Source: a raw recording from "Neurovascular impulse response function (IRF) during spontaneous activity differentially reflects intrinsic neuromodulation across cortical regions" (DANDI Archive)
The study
The authors use widefield imaging of dorsal cortex in awake, head-fixed mice to ask whether the coupling between spontaneous neuronal activity and blood signals depends on neuromodulators. Pupil, whisking and body movement track arousal.

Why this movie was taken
It is one of many resting-state recordings; no stimulus is given, and it may be uneventful. A female Thy1-jRGECO1a mouse with a one-sided window and an electrode array (edges may show). Left: neuronal calcium (jRGECO1a). Middle: acetylcholine (GRAB-ACh). Right: total haemoglobin (dilating vessels brighten). Same field, anterior up, possibly rotated or mirrored; single cells are not resolved. Brighter is more, relative to each pixel's clip median, so steady levels are lost. The calcium ring is a fixed feature, not a wave. A 54 s excerpt, 0.3 s per frame; in the middle and right panels every second frame is interpolated. Smoothed and corrected for haemoglobin absorption; vessel artefacts may remain; motion and bleaching uncorrected. Scale not recorded. Whisking is raised over about 0-12 s and again at 30-32 s; movement is highest at 2-10 s; the pupil is smallest at 20-24 s and large at 0-10 and 32-40 s.

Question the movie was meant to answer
How do calcium, acetylcholine and blood volume vary across the cortex at rest, and how do they relate to each other and to arousal?

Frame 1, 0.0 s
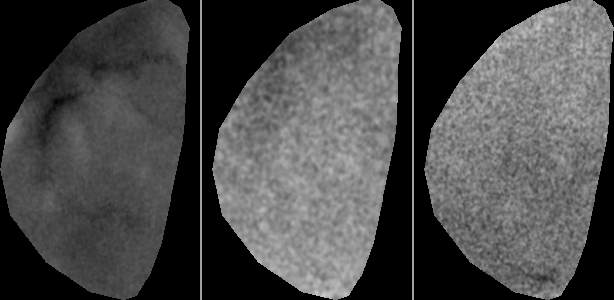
The dorsal cortex of an awake mouse is being followed at rest through three linked signals. Thy1 neurons, mainly excitatory pyramidal cells, carry jRGECO1a, which brightens as spiking and synaptic input raise their calcium; each pixel pools many cell bodies, dendrites and axons. Acetylcholine, released largely by basal forebrain axons, is reported by GRAB-ACh, and total haemoglobin reports local blood volume. In other work, active neurons and astrocytes relax arteriolar smooth muscle, so blood volume follows calcium by roughly a second or two, while acetylcholine rises with whisking, running and pupil dilation. The recording asks whether that neurovascular coupling holds steady or shifts with arousal.

The animal starts out aroused, with whisking raised and the pupil large. Acetylcholine is already fairly high over central and posterior cortex and lower along the anterolateral edge, which fits a cholinergic tone that is broad but not uniform. Calcium is low to moderate and fairly even, with no regional burst; the dark arcs probably belong to the fixed ring or to vessels, so I would not read them as silenced neurons. Blood volume is slightly higher anteriorly than posteriorly, possibly left from activity before the clip. One frame cannot establish coupling or its delay.

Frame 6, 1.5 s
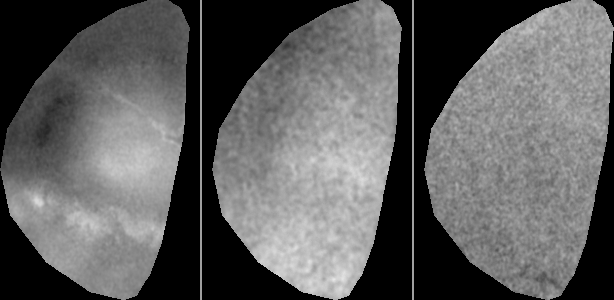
Cortical excitatory neurons are being recruited over a wide area, and acetylcholine is rising with them. Between 0.3 and 0.6 s, calcium rises briefly in lateral cortex and then fades there. From 0.9 s it builds in central-medial and posterior cortex, steepest in the last 0.3 s, while anterior and anterolateral cortex stay low. That order could be activity spreading medially or two separate events. Whisking is already raised and movement peaks soon after, so this is probably arousal- or movement-related drive through thalamocortical and cortical circuits, with sensory feedback possible.

GRAB-ACh brightens mainly over the same central-medial and posterior territory, suggesting stronger basal forebrain release there, though shared timing does not show which signal drives the other. Blood volume shows no matching focus and only becomes slightly more even, as expected if vessels lag neurons.

The lateral arc switches between dark and bright and the oblique vessel line lights up, so brain motion or imperfect haemoglobin correction probably contributes to those sharp edges and the patchy posterior band.

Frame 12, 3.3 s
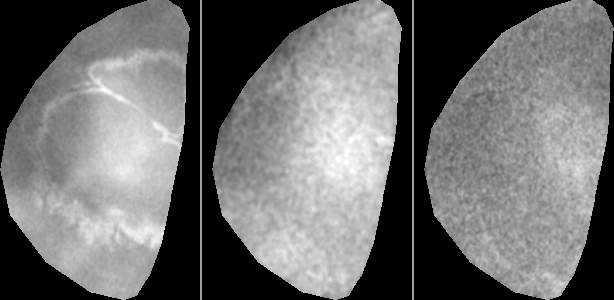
Medial cortex is now activated in all three signals, and blood volume joins within about a second. Calcium peaks briefly in a small posteromedial patch at 1.8 s, dips by 2.1-2.4 s, then builds again as a broader central-medial domain through 3.3 s. These look like two bouts of excitatory recruitment, the second as strong movement begins, so motor-related and sensory feedback drive are both plausible. Lateral cortex remains lower.

Acetylcholine also sags and recovers, but its peak moves from posterior toward central-medial cortex, suggesting that release or clearance differs between regions rather than one uniform arousal signal.

Haemoglobin steps up by about 0.4 µM across nearly the whole cortex between 1.2 and 1.8 s, so part of the rise is brain-wide and probably arousal-linked. Medial cortex then climbs further, to about 0.8 µM by 2.4 s, while frontal and lateral cortex fall back. Medial calcium began building at 0.9-1.5 s, so this regional part trails it by roughly a second, which fits arteriolar dilation following neurons.

The branching lines brightening from 2.4 s follow vessels and the fixed ring without matching lines in haemoglobin, so an artefact over vessels is likelier than neuronal firing.

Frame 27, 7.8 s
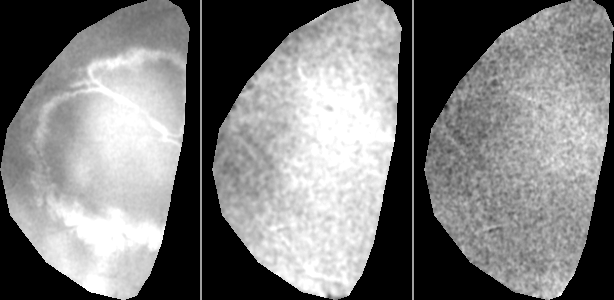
Excitatory neurons keep firing in repeated bouts while the mouse moves, and the last bout is the broadest. At 4.2 s calcium peaks in two patches, one medial and one more lateral. It ebbs by 4.8 s, returns mainly medially at 5.4 s while posterior cortex is low, and shows the paired patches again, in the same places, at 6.0-6.9 s. By 7.8 s activity has merged across central-medial cortex and risen posteriorly. The recurring patches suggest separate sensorimotor territories, perhaps limb or whisker areas driven by movement and its feedback, rather than a travelling wave.

Acetylcholine also fluctuates, then reaches its broadest, strongest level at 7.8 s, fitting greater cholinergic release during movement. Medial blood volume stays raised and rises in steps: it bumps up at 4.8 s, about a second after the 3.6-3.9 s calcium peak, and reaches its highest level, about 1.2 µM, at 6.6-7.2 s after renewed activity from 5.7 s. Slow arteriolar dilation therefore blurs the bouts without erasing them; the final surge is too recent to judge its vascular response.

The calcium lines over vessels brighten in place, in step with calcium itself and without the paired bright and dark edges that a shift would give. They are probably a fixed correction or baseline artefact over vessels more than brain motion, though faint haemoglobin lines could include small movements.

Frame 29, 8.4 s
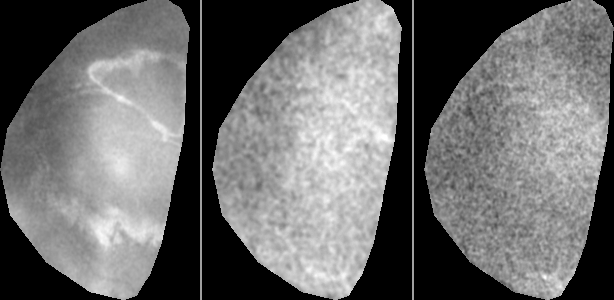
The broad bout of excitatory activity narrows and then collapses. At 8.1 s calcium is still climbing in medial cortex just behind the oblique vessel while posterior cortex is already falling. By 8.4 s most of the cortex has dropped, leaving a small focus at the posterior edge of that medial peak, where the medial member of the earlier pair lay. Regions therefore leave the bout at different times. The focus may be neurons still driven by movement feedback, or simply slower to decay, since jRGECO1a outlasts spiking by some hundreds of milliseconds.

Acetylcholine also falls broadly, by about a third, though it stays higher medially than laterally. Reduced release plus breakdown by acetylcholinesterase could explain this, but the drop is quick for GRAB-ACh. The calcium ring and lateral vessel lines fade with it, as they do whenever calcium itself falls.

Medial blood volume has eased from its 7.2 s peak but is still about 0.8 µM, while anterior cortex is near or below its median. It probably still reflects earlier bouts; any response to this one would be only beginning.

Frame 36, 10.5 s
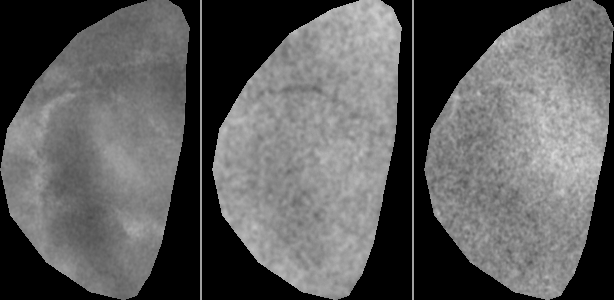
Medial excitatory neurons fire one more strong bout and then quieten as the period of strongest movement ends, while blood volume there follows each bout about a second later. The drop at 8.4 s was therefore a pause, not the end of activation. Medial calcium recovers slightly at 8.7 s, dips through 9.0-9.3 s, peaks sharply at 9.6 s while posterior cortex is already lower, then fades by 10.5 s. A low-calcium band next to the medial territory extends posteriorly, perhaps through reduced drive or local inhibition, though clearing blood artefacts could contribute.

Acetylcholine declines from its broad level at 8.7-9.0 s and becomes more even by 10.2-10.5 s, suggesting that cholinergic release is easing even though whisking remains raised. Medial haemoglobin bumps up at 9.0 s, after the 7.8-8.1 s calcium peak, falls to about 0.5 µM at 9.6-10.2 s, and is rising again by 10.5 s as calcium falls. This fits delayed arteriolar dilation that partly relaxes between bouts. The 10.5 s haemoglobin frame is interpolated, so the exact delay of the last rise is uncertain.

Vessel lines fade in calcium and darken in GRAB-ACh, so correction error still affects those edges.

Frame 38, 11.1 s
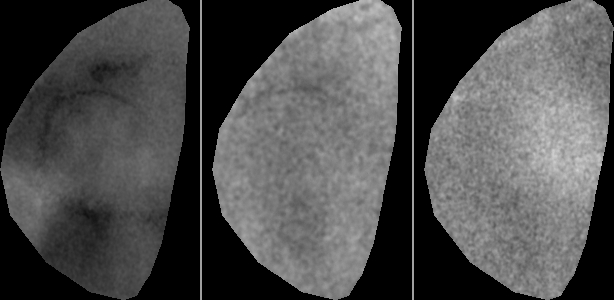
Excitatory cortex goes quiet over a wide area once strong movement has ended, but regions drop out in sequence. By 10.8 s calcium has faded from the central-medial band and deepened its low in posterior cortex, while a frontal low appears. By 11.1 s anterolateral cortex has dropped too and the posteromedial patch is gone, leaving the posterolateral edge relatively active. Neurons there may still receive sensory drive, perhaps from the continuing whisking. Elsewhere, loss of movement-related input and recurrent inhibition could both lower firing.

Acetylcholine falls sharply everywhere between 10.2 and 10.8 s, by about 1.5% ΔF/F, almost to its clip median, just as movement stops and the pupil shrinks. This fits cholinergic release ending with the movement. The fall lacks calcium's sharp regional pattern, suggesting that changing cholinergic tone alone does not set which areas fall silent.

Medial blood volume rises to a late peak of about 1 µM at 10.8 s, 1.2 s after the last medial calcium peak, while calcium is already near its median, then begins to ease. The deepest posterior calcium loss lies where haemoglobin is not raised, so blood absorption is an unlikely sole cause. The lateral ring's abrupt reversal remains suspect.

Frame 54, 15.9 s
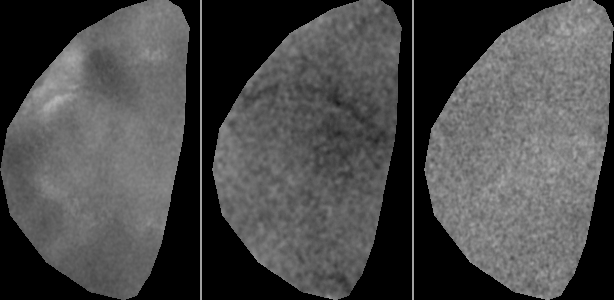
Excitatory cortex shifts from broad, movement-linked bouts to smaller regional ones as arousal eases. Calcium recovers laterally by 12.0 s while posterior cortex is still low, then a frontomedial patch is active at 12.6 s. Lateral cortex fires at 13.5 s, is low by 13.8-14.1 s, and fires its strongest bout of this interval at 14.7 s, spreading well inside the fixed ring. It is quiet again at 15.0 s, when a posterolateral patch and the anterolateral edge are active; the latter stays active to 15.9 s. These look like separate networks taking turns, probably through recurrent and thalamocortical drive, since no continuous front links them.

Acetylcholine falls, most persistently in central-medial cortex, consistent with weaker cholinergic release after movement and whisking. It recovers slightly at 15.0-15.6 s. Incomplete blood correction could add to the medial low, but it remains as haemoglobin there declines.

Medial blood volume has faded by 13.2 s, rises briefly at 14.4 s and is nearly even by 15.9 s, as expected if arterioles regain tone after medial firing ends. Neither lateral bout leaves a clear haemoglobin rise in the following 2 s, so the response there may be too small to resolve.

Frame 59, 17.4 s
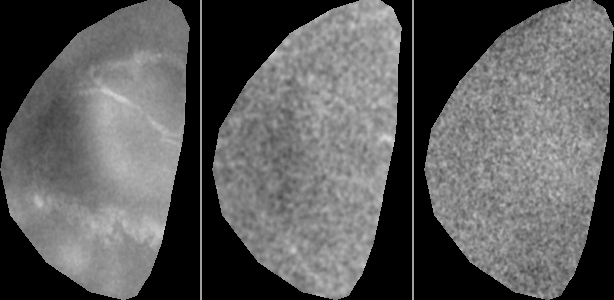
Excitatory activity swings from lateral to medial cortex, and acetylcholine rebounds with only a small stir of behaviour. After a broad calcium dip at 16.2 s, lateral neurons build to a peak at 16.8 s while medial and posterior cortex stay low. By 17.1 s the lateral bout has collapsed and calcium rises behind the oblique vessel, strengthening by 17.4 s as posterior cortex joins. This is the medial and posterior territory that was active during movement, and whisking and body movement both tick up slightly at 16-18 s, so a brief twitch may have recruited it. Competing networks under shifting thalamocortical drive could also explain the near-simultaneous exchange.

Acetylcholine drops to a broad low at 16.2-16.8 s, deepest medially, then rises across the whole cortex by 17.4 s, least in the lateral territory where calcium has fallen. A brief arousal-related cholinergic pulse is plausible; the 17.1 s value is interpolated, so its order relative to calcium is unresolved.

Haemoglobin is slightly lower by 17.4 s, mainly anteriorly and posteriorly, too early for a response to the medial bout. Imperfect blood correction could inflate the shared rise and the bright vessel lines, but not easily explain the opposite lateral calcium fall.

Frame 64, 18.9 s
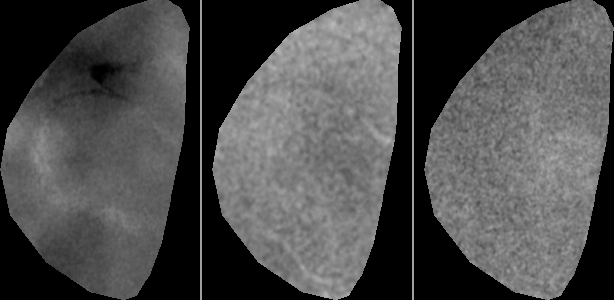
Excitatory activity passes back from medial to lateral cortex, and blood volume rises medially after the brief bout there. Medial calcium has collapsed by 17.7 s as an anterolateral patch peaks. Lateral neurons are strongly active by 18.3 s, together with a posterior patch, and weaken by 18.9 s while frontal and posterior cortex fall low. Rapid recurrent excitation followed by local inhibition could produce these short turns. The lateral activity extends beyond the fixed ring, but the darkest frontal spot lies on a vessel junction that was bright at 18.0 s, so artefact probably deepens it.

Medial haemoglobin is higher by 18.0 s, about 1 s after calcium began rising there, fitting early arteriolar dilation. Lateral cortex shows no comparable rise after its 16.8 s bout, which was briefer and smaller in area, so its response may simply be below what can be resolved.

Acetylcholine stays raised and fills in laterally and anteriorly by 18.6 s, so the rebound outlasts the medial bout. Whisking and movement remain slightly up, so lingering arousal may sustain it. Its relative medial low overlaps raised haemoglobin, so incomplete blood correction may contribute.

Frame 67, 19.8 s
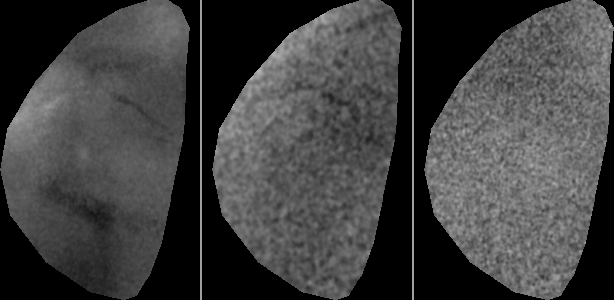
Excitatory neurons at the anterolateral edge fire a brief, strong bout while acetylcholine and blood volume fall across much of cortex. Lateral calcium is modest at 19.2 s, surges anterolaterally at 19.5 s and has mostly faded by 19.8 s, when a band across posterior cortex drops low and the frontal low lifts. The turn-taking between regions therefore continues, probably through local recurrent excitation cut short by inhibition. The ring sharpens the bout's inner edge, but the activity fills the cortex outside it.

Acetylcholine falls most in central-medial and frontal cortex and stays higher anterolaterally. With the pupil nearing its smallest, weaker basal forebrain release is likely, though darkened vessel lines show that correction error contributes. A local neuronal burst can evidently occur during falling cholinergic tone.

Haemoglobin drops everywhere between 18.6 and 19.2 s, by about 0.4 µM, too uniformly to follow any one territory's firing. By 19.8 s lateral and central-lateral cortex have begun to recover, by about 0.2 µM, while medial cortex has not. That is about 1.5 s after the 18.3 s lateral bout and fits delayed dilation superimposed on the global fall; the newest burst is too recent to judge.

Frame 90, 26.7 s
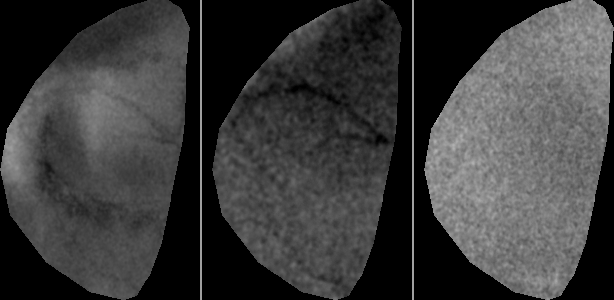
With the pupil at its smallest, lateral excitatory neurons fire their strongest bout since movement stopped, and blood volume then rises everywhere as the pupil re-enlarges. Lateral and posterior calcium is up by 21.0 s. At 22.2 s the bout fills posterolateral and lateral cortex, about a fifth of the window, while frontal cortex and the anterolateral edge are low. It has largely collapsed by 22.5 s, but the anterolateral edge and a posterolateral band re-fire at 22.8 s. Low arousal may favour such synchronous recurrent bursts, ended by inhibition or adaptation. A lateral bout at 25.8 s, sharpened by the ring, and a central-medial one at 26.7 s come after the pupil has widened; the branched frontal brightening at 24.3 s follows vessels and is suspect.

Haemoglobin climbs from 22.2 s in all regions, by about 0.5 µM at 23.4 s, and peaks at 24.0-24.6 s, most in frontal cortex, where calcium had been low. The bout itself leaves at most a small posterolateral excess at 22.8-23.4 s, so most of this rise is a brain-wide vascular influence. In other work a global blood component tracks pupil-linked arousal (PMC4922613), which would fit the pupil widening at 24-26 s.

Acetylcholine falls to a low at 24.0 s, recovers by 25.2 s, and reaches a deeper low at 26.4-26.7 s, deepest frontally. Weaker cholinergic release is plausible, but the pupil is already large then, so pupil size and acetylcholine part company. Haemoglobin is near its median at 26.7 s, so absorption alone is an unlikely cause, although dark vessel lines show some artefact.

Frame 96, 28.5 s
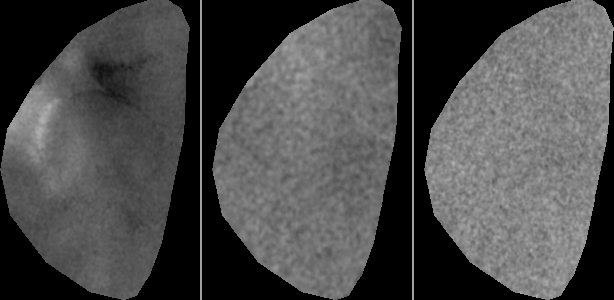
Excitatory activity moves rapidly between cortical territories while acetylcholine recovers from its low, before whisking is raised again. The central-medial bout broadens into posteromedial cortex at 27.0 s as anterolateral cortex falls low, then collapses by 27.3 s. Calcium next rises in a fronto-central strip and a lateral patch at 27.6 s, at the anterolateral edge at 27.9 s, centrally at 28.2 s and far laterally by 28.5 s. These jumps fit brief recurrent bursts cut short by inhibition, not a continuous front. The dark ring and vessel lines at 27.0–27.3 s are probably artefact, though the lateral activity at 28.5 s extends beyond the ring.

GRAB-ACh stays low through 27.6 s, then brightens broadly, least in medial cortex. The pupil has been large since about 24 s, so renewed basal forebrain release, if that is the cause, trails the pupil by several seconds rather than marking the first return of arousal. Mean haemoglobin barely changes meanwhile, so residual absorption is an unlikely sole cause.

Blood volume becomes more even: its lateral excess fades while medial cortex rises by about 0.25 µM between 27.0 and 28.2 s, about a second after the central-medial bout there, which fits delayed arteriolar dilation.

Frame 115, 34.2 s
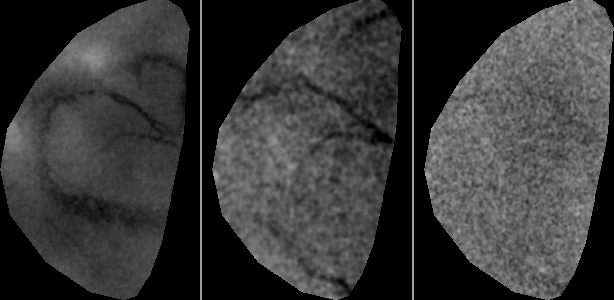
As whisking rises again, a small frontal focus and lateral cortex alternate and acetylcholine climbs, after which blood volume falls to its lowest so far. Lateral neurons burst strongly at 29.1 s and are low by 30.3 s. A compact anterolateral focus in frontal cortex fires at 29.7-30.0 s, at the edge of the raised whisking, and again at 30.6 and 31.2 s. It gives way to broader lateral activity at 32.4 s, and is active again at 33.3 and 34.2 s. This may be orofacial or whisker-related motor cortex, though it outlasts the raised whisking. It lies beside a vessel junction that is dark in other frames, so artefact may sharpen it. GRAB-ACh brightens locally with it, which could mean local release or calcium-signal crosstalk.

Acetylcholine falls again at 29.4 s, so the recovery at 28.5 s was not yet sustained. It then rises to a broad high at 33.0-33.6 s, fitting renewed basal forebrain release. Its abrupt drop at 34.2 s comes with dark vessel lines, so correction error probably exaggerates it.

Haemoglobin is raised at 30.6-31.8 s, then falls by about 1 µM over two seconds across the whole cortex, deepest centrally and medially at 33.6 s, and has only begun to recover by 34.2 s. Reduced medial drive could contribute, but the breadth fits arousal-linked noradrenergic constriction better; noradrenaline is not measured here.

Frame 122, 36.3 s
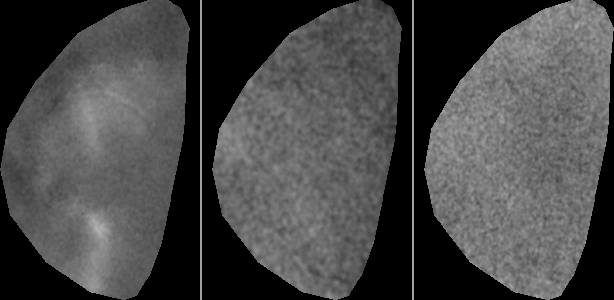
Lateral and anterolateral excitatory networks shut down and re-fire within about two seconds while the pupil is large, then activity moves inward and posteriorly. The anterolateral focus is lost by 34.5 s and the far-lateral one by 34.8 s, when mean calcium is at its lowest so far. The focus returns at 35.1-35.4 s beside a central-lateral strip, then fades. The lateral edge bursts strongly at 36.0 s but is low by 36.3 s, when a central strip and a narrow posterior patch, perhaps visual cortex, become active. Recurrent excitation curtailed by inhibition fits these short turns, which therefore are not confined to low arousal.

GRAB-ACh falls across the whole cortex to its deepest low so far at 34.8 s, deepest frontally, then recovers much of the way by 36.0 s. A brief lull in cholinergic release is possible despite the large pupil. Dark vessel lines show that artefact deepens both lows. Yet haemoglobin was higher at 31.2 s without such a low, and the animal is still, so absorption or body movement alone would not explain it.

Blood volume rebounds by about 0.9 µM everywhere between 33.6 and 34.8 s, then declines, most in medial cortex. Delayed dilation after the lateral bouts may contribute, but this breadth suggests a global vascular drive, such as release from the preceding constriction.

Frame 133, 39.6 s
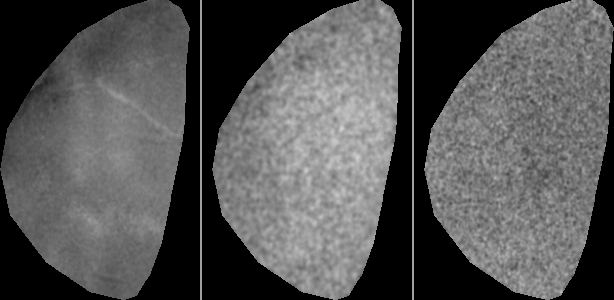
Acetylcholine dips and then surges across cortex as the animal stirs and blood volume eases, while excitatory activity keeps switching between small territories. GRAB-ACh is low at 37.2-37.5 s, deepest frontally, recovers by 38.4 s and is high by 39.6 s, most in central-medial cortex and least at the lateral edge. Body movement is at its highest since 10 s, whisking is slightly up and the pupil is at its largest at 38-40 s, so this probably reflects a movement-linked burst of basal forebrain release.

Calcium in the central strip and posterior patch is low by 36.9 s, when the anterolateral edge fires. Lateral neurons follow at 37.8 s and more strongly at 38.1 s, then the posterior patch re-fires at 39.0 s with a small frontal focus and largely fades by 39.6 s. Its return in exactly the same place supports a discrete, perhaps visual, network. Haemoglobin over that patch is about 0.15 µM above the rest of cortex at 39.6 s, fitting local dilation within a second.

Haemoglobin stays laterally raised at 37.5 s, about 1.5 s after the 36.0 s lateral burst, then eases to just below its median by 39.6 s, lowest centrally and medially. This is a much weaker fall than at 33.6 s, so constriction is only a possibility, and the bright oblique vessel shows that artefact persists.

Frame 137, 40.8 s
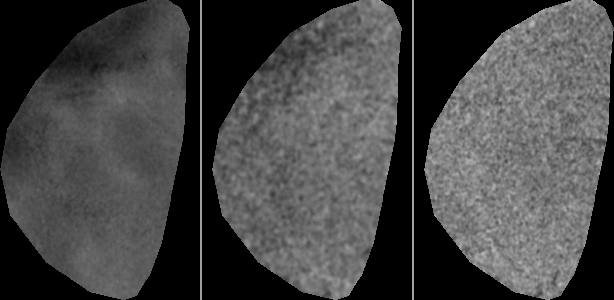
Around a brief stir of the body, excitatory cortex fires its broadest bout since the early movement, then quietens as acetylcholine drops. At 39.9 s a medial and a more lateral patch light up together, along with medial and posterior cortex, covering about half of the window. The pair lies where it did at 4.2 and 6.3 s, which supports stable sensorimotor territories, probably limb areas. Body movement and whisking are raised at 38-40 s, so the pair again appears to accompany movement or its sensory feedback. By 40.2 s the lateral patch has given way to a low while the medial one persists as a fading strip and posterolateral cortex stays active. By 40.8 s calcium is low widely, deepest frontally and anterolaterally, fitting inhibition after a recurrent burst.

GRAB-ACh remains high through 40.2 s, then is low by 40.8 s, most frontally and anterolaterally, suggesting that the cholinergic surge has ended with the movement. Haemoglobin changes little for so broad a burst: it is low at 40.2 s and recovers by only about 0.15 µM by 40.8 s, roughly to its median, with no excess over the paired patches. Any delayed dilation is therefore small or masked by a falling global vascular drive. Residual absorption probably deepens the shared frontal lows.

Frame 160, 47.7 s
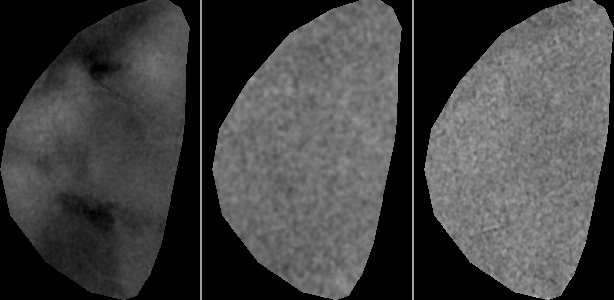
Excitatory activity re-forms in small separate territories, while acetylcholine and blood volume make modest opposite swings. A lateral patch fires at 41.4 s and an oblique central strip at 42.0-42.3 s. By 43.2 s the anterolateral edge and medial-posterior cortex are active while lateral cortex is low. Lateral cortex fires at 44.1 s, a posterolateral patch at 44.4 s, the frontal focus at 44.7 s and lateral cortex again at 46.2 s, between widespread lows at 45.0-45.3 s and 46.5-46.8 s. Lateral and frontomedial neurons are weakly active at 47.7 s as posterior cortex falls. Recurrent excitation and inhibition probably still drive this turn-taking; the dark ring and vessel lines are suspect.

GRAB-ACh is slightly high centrally and medially at 42.0 s, when haemoglobin is low there, about 0.5 µM below its median. At 46.8 s GRAB-ACh is low, most at the anterolateral edge, as haemoglobin rises everywhere to just above its median; both are more even by 47.7 s. A shared arousal rhythm acting on cholinergic axons and arterioles is plausible, though residual absorption could mimic this opposition. The low haemoglobin at 42.0 s, 2 s after the broad 39.9 s burst, shows that a large neuronal bout need not leave raised blood volume behind.

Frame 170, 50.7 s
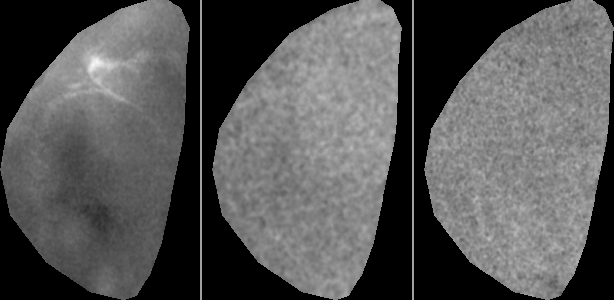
Excitatory activity passes from lateral to central-medial cortex, and this time acetylcholine shows a partly matching regional shift. Calcium rises at the anterolateral edge by 48.6 s and becomes a strong lateral burst at 49.2 s. By 49.8 s the lateral territory is low and central-medial cortex is broadly active, persisting at 50.1 s before fading by 50.7 s. Inhibition or adaptation probably ends the lateral burst as another network is recruited. The ring and frontal vessels switch from dark to bright, so the final frontal rise is only partly credible as neuronal.

GRAB-ACh is broadly high at 48.6 s, then falls frontally and is highest centrally, medially and posteriorly at 49.8 s. Regional cholinergic release is plausible, but haemoglobin has the opposite pattern, low medially and higher anterolaterally, so residual absorption could contribute. The anterolateral haemoglobin rise trails local calcium by about 1 s, consistent with early dilation. Medial haemoglobin is higher by 50.7 s, after medial calcium, but that frame is probably interpolated, so the lag is approximate.

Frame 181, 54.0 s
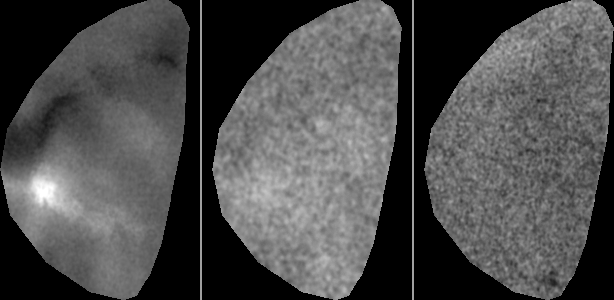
Excitatory activity alternates between lateral and frontal territories, then erupts in an intense posterolateral focus, while blood volume falls medially and rises only anterolaterally. Lateral neurons burst at 51.3 s, are deeply low by 51.9 s and are active anterolaterally at 52.2 s, fitting recurrent excitation cut short by inhibition. The frontal focus fires strongly at 51.6 s and again at 52.5-52.8 s, the second time beside a weaker central-lateral strip. By 54.0 s the posterolateral focus is the strongest local activity since movement stopped, with a weaker band extending toward posteromedial cortex. It lies close to the peak of the 22.2 s bout, so this territory has fired before, here more focally. It may be a sensory area engaging connected regions. The dark ring edge is suspect, but the focus lies apart from it.

GRAB-ACh is broadly high at 51.0–51.9 s, its strongest level since 18.6 s, then declines, most frontally. At 54.0 s it is clearly higher over the posterolateral focus than elsewhere, which could mean local release or calcium-signal crosstalk.

Haemoglobin is low widely by 52.2 s, then rises anterolaterally by 53.4 s, about 1–2 s after the bursts, fitting delayed dilation. The medial low after high acetylcholine again suggests arousal-linked constriction, though residual absorption remains possible. The clip ends before the final focus's vascular response could be seen.

